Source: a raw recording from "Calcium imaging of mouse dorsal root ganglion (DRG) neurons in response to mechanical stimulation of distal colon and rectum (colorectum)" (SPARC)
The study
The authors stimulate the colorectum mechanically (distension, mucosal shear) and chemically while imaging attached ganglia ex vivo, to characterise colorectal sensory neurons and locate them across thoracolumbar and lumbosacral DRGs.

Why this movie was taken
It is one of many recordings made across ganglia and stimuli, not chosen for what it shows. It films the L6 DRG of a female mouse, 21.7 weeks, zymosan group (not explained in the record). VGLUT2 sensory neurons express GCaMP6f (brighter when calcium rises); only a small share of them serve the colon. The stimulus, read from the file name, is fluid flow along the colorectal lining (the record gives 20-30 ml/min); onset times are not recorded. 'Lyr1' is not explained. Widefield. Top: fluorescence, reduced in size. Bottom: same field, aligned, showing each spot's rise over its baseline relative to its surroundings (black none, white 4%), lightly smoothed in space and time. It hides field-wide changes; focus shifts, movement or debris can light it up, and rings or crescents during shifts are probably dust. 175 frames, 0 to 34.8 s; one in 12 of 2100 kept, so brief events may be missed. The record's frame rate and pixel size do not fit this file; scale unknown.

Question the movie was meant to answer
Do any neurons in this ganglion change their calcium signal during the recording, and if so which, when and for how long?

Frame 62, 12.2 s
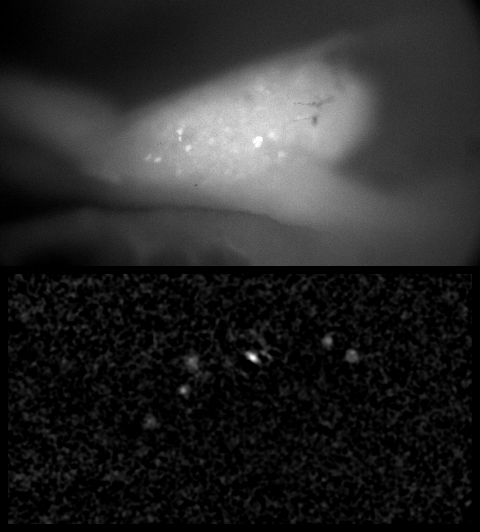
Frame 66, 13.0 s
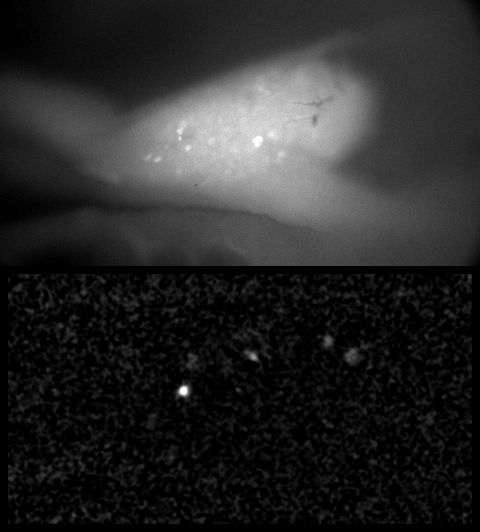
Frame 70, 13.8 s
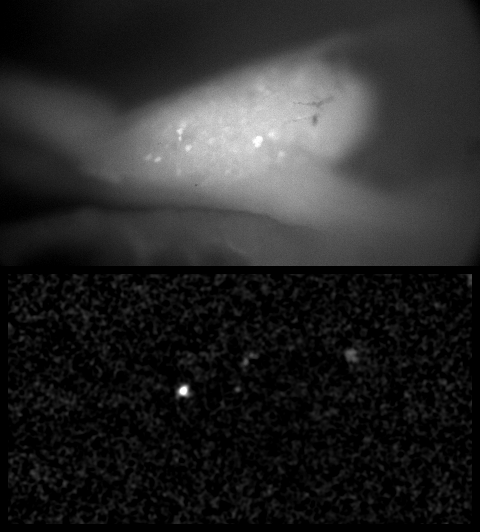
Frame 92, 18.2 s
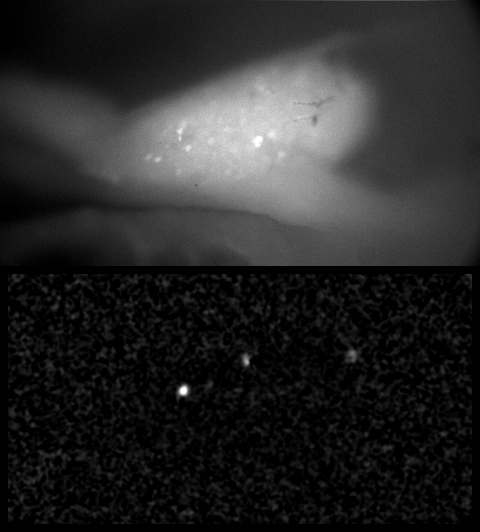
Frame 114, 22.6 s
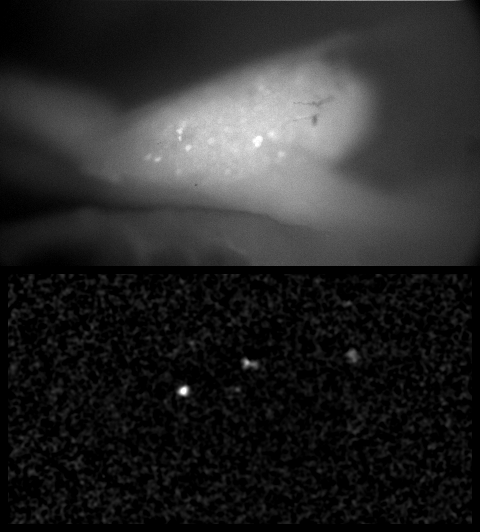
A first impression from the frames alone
One neuron holds high calcium for about 12 s while other cells' transients last about 2 s. Frames: the signal rises from 12.0 s, reaches the display ceiling by about 12.6-12.8 s, stays compact and fixed until about 24 s, and is modest by 27.0 s. Earlier notes put raw fluorescence at about 7.5%, sagging to about 6%, then about 2.5% above baseline. Established: somatic calcium falls within seconds once spiking stops, as the lower-margin cell's time constant near 1.6 s shows here. Inference: sustained spiking with a slowly falling rate, as in a slowly adapting afferent under steady flow or an intrinsically firing, possibly sensitised cell. Slow release from internal stores or poor calcium extrusion could also make a plateau without spikes. The cell starts about 7 s after the 5.2 s jolt, so a direct shear response would need a long latency or a late stimulus.

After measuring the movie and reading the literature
One sensory neuron stays switched on, then revives
In a mouse sensory ganglion still attached to the colon, one nerve cell that had been quiet brightened 12 seconds into one recording, stayed bright for about 12 seconds, dimmed by over half and brightened again without returning to rest, while its spot stayed silent in five other recordings of the same ganglion; what drove it is unknown.

One cell, in one of six movies of this ganglion, shows a genuine long calcium bout. Its cause is untested: spikes were not recorded, stimulus times are unknown, and no second shear run exists at its focal plane.

The spot is flat until 11.8 s, rises over about a second to 7.5-8%, sags to 6% by 24 s and falls to about 2.5% by 27 s. It then climbs again to 6-7% at the end of the file, with the same centre and width, so the first reader's account stops too early. Movement, focus and processing cannot make this: 354 control discs changed by less than 0.75%, the gradient converts drift into about 0.1%, and the trace is the same with no alignment or background subtraction. Keeping one frame in twelve hides ripple but cannot create a 12 s rise. The active body lies beside a pair of permanently bright spots and is not one of them.

The contrast with other cells is overstated. Twelve of 36 active spot-recordings across the six movies, three of eight in this one, stay above half-height for at least 6 s, though a few may be optical. One near the blunt end lasts 21 s. Only some give brief transients, with decay constants of 1.3-2.35 s.

If this cell clears calcium like those, the slow decline and revival need continued input, and spiking is the ordinary source. Against that, ripple was not beyond the control range, and with the longest decay constant the implied input almost vanishes for a while. A spike-free plateau therefore keeps about 30%.

Flow is a weak trigger. It appears to begin at about 5 s, so the delay would be 7 s; the spot is silent in both other shear runs, at other planes, and in all three distension runs, one at the same plane; mucosal afferents are described as firing brief bursts. The largest disturbance in any of the six movies comes about 1 s before onset, but that is one event and one cell, and no other followed spot clearly turned on with it. A spontaneous bout is at least as likely. Nothing shows that the cell serves the colon or that zymosan matters.

Ongoing activity in sensory neurons during inflammation has been imaged (PMC11017743), poking injured ganglia triggers delayed clustered firing (PMC12140901), and long trains can give plateaus (PMC6709205). The passages read in the laboratory's papers do not describe this event. What is left is one clean example of a familiar kind of activity.

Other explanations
1. Focus, motion, drift, debris, bleaching or processing: below 3%. Against: controls, ring, fixed centre and width, tiny gradient, and the unaligned trace.
2. Spike-free plateau (internal-store release, slow extrusion): about 30%. For: rise over about 1 s, smooth sag, no ripple beyond controls (late noise ratio 1.6 is only marginally above their 95th percentile of 1.48). Against: the late re-rise needs a second input.
3. Slowly adapting flow response: about 15%. For: occurs in a shear run; silent in distension at the same plane, as a mucosal cell would be. Against: about 7 s after the step that probably marks flow onset (5.0-5.2 s in Lyr1 and Lyr2; weak and about 6-7 s in Lyr3); 0 of 2 other shear runs (different planes); a review says mucosal afferents fire brief bursts. The spot at x352,y87, rising within about 1 s of the 5.2 s step and held 21 s, fits better, though a change of tissue position at that step is a confound.
4. Discharge set off by the 10.8 s disturbance: about 30%. For: the largest disturbance in six movies precedes onset by about 1 s. Against: 1 of 1, untested; of 9 spots followed only this one clearly newly turned on (one, x327,y74, flickered, but was already active); the smaller steps in other runs (15.0 and 21.4 s in Lyr1_1d, for instance) did not excite it.
5. Spontaneous or sensitised firing: about 40%. For: no repeat, irregular course. Against: no rest-only recording or non-zymosan movie to compare; sensitisation is untested.
6. Non-neuronal cell: below 3% (VGLUT2-driven reporter, soma-like body).

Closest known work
NEAREST: PMC11017743 (opened in part): in vivo DRG GCaMP6s, spontaneous activity after CFA silenced by lidocaine on the nerve. Same: ongoing activity in DRG somata in an inflammation model. Differs: skin/joint, slow indicator, in vivo. Left as new: one fused, two-phase bout in an L6 ganglion ex vivo; an example, not a principle.
PMC7991386 (opened in part): same group, reporter and preparation; repetitive firing raises the GCaMP6f level. Differs: evoked and brief in the passages read.
PMC6513768 (opened in part): same preparation, 791 colorectal neurons, four classes; at 8 Hz spikes merge into a raised signal. Differs: no plateau outlasting or delayed from stimulus in the passages read.
PMC6709205 (opened in part): trains over 50 action potentials can give a plateau during decay in PV DRG neurons. Differs: driven trains.
PMC12140901 (opened in part): poking vessels in injured DRG, also ex vivo, triggers clustered firing 5-20 s later (time course in vivo), Piezo2-dependent. Differs: clusters after nerve injury and none in normal ganglia; here one cell.
PMC6288476 (opened in part): review; mucosal afferents silent at rest, brief burst to stroking. Contrasts with this plateau.
PMC5106201 (opened, keyword search only): nothing relevant found.
PMC3791392 (abstract only): stretch-activated firing of colonic spinal afferent endings.

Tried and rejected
Rejected: motion/focus (fixed footprint, gradient, 354 control discs), saturation, alignment or background subtraction as the source (unaligned trace agrees), the bright static pair as the source (offset about 7 px), 'others last about 2 s' (12 of 36 spot-recordings last 6 s or more), repetition at this spot (0 of 5 movies).
Came out against or undecided for my reading: ripple not beyond controls; implied input nearly zero (0.19) if tau is 2.35 s; only this one of 9 followed spots clearly turned on anew after the disturbance; slow correlation of the signal with dx of -0.49 and with dy of -0.33 after onset, too small in pixels to matter given the gradient.
Could not be run: full-rate data, stimulus alignment, nerve block, soma recording, rest-only recording, same-plane shear repeat; T12, L5, L1 movies not opened (limit of 5). Reading 'Lyr' as focal layer is an inference.

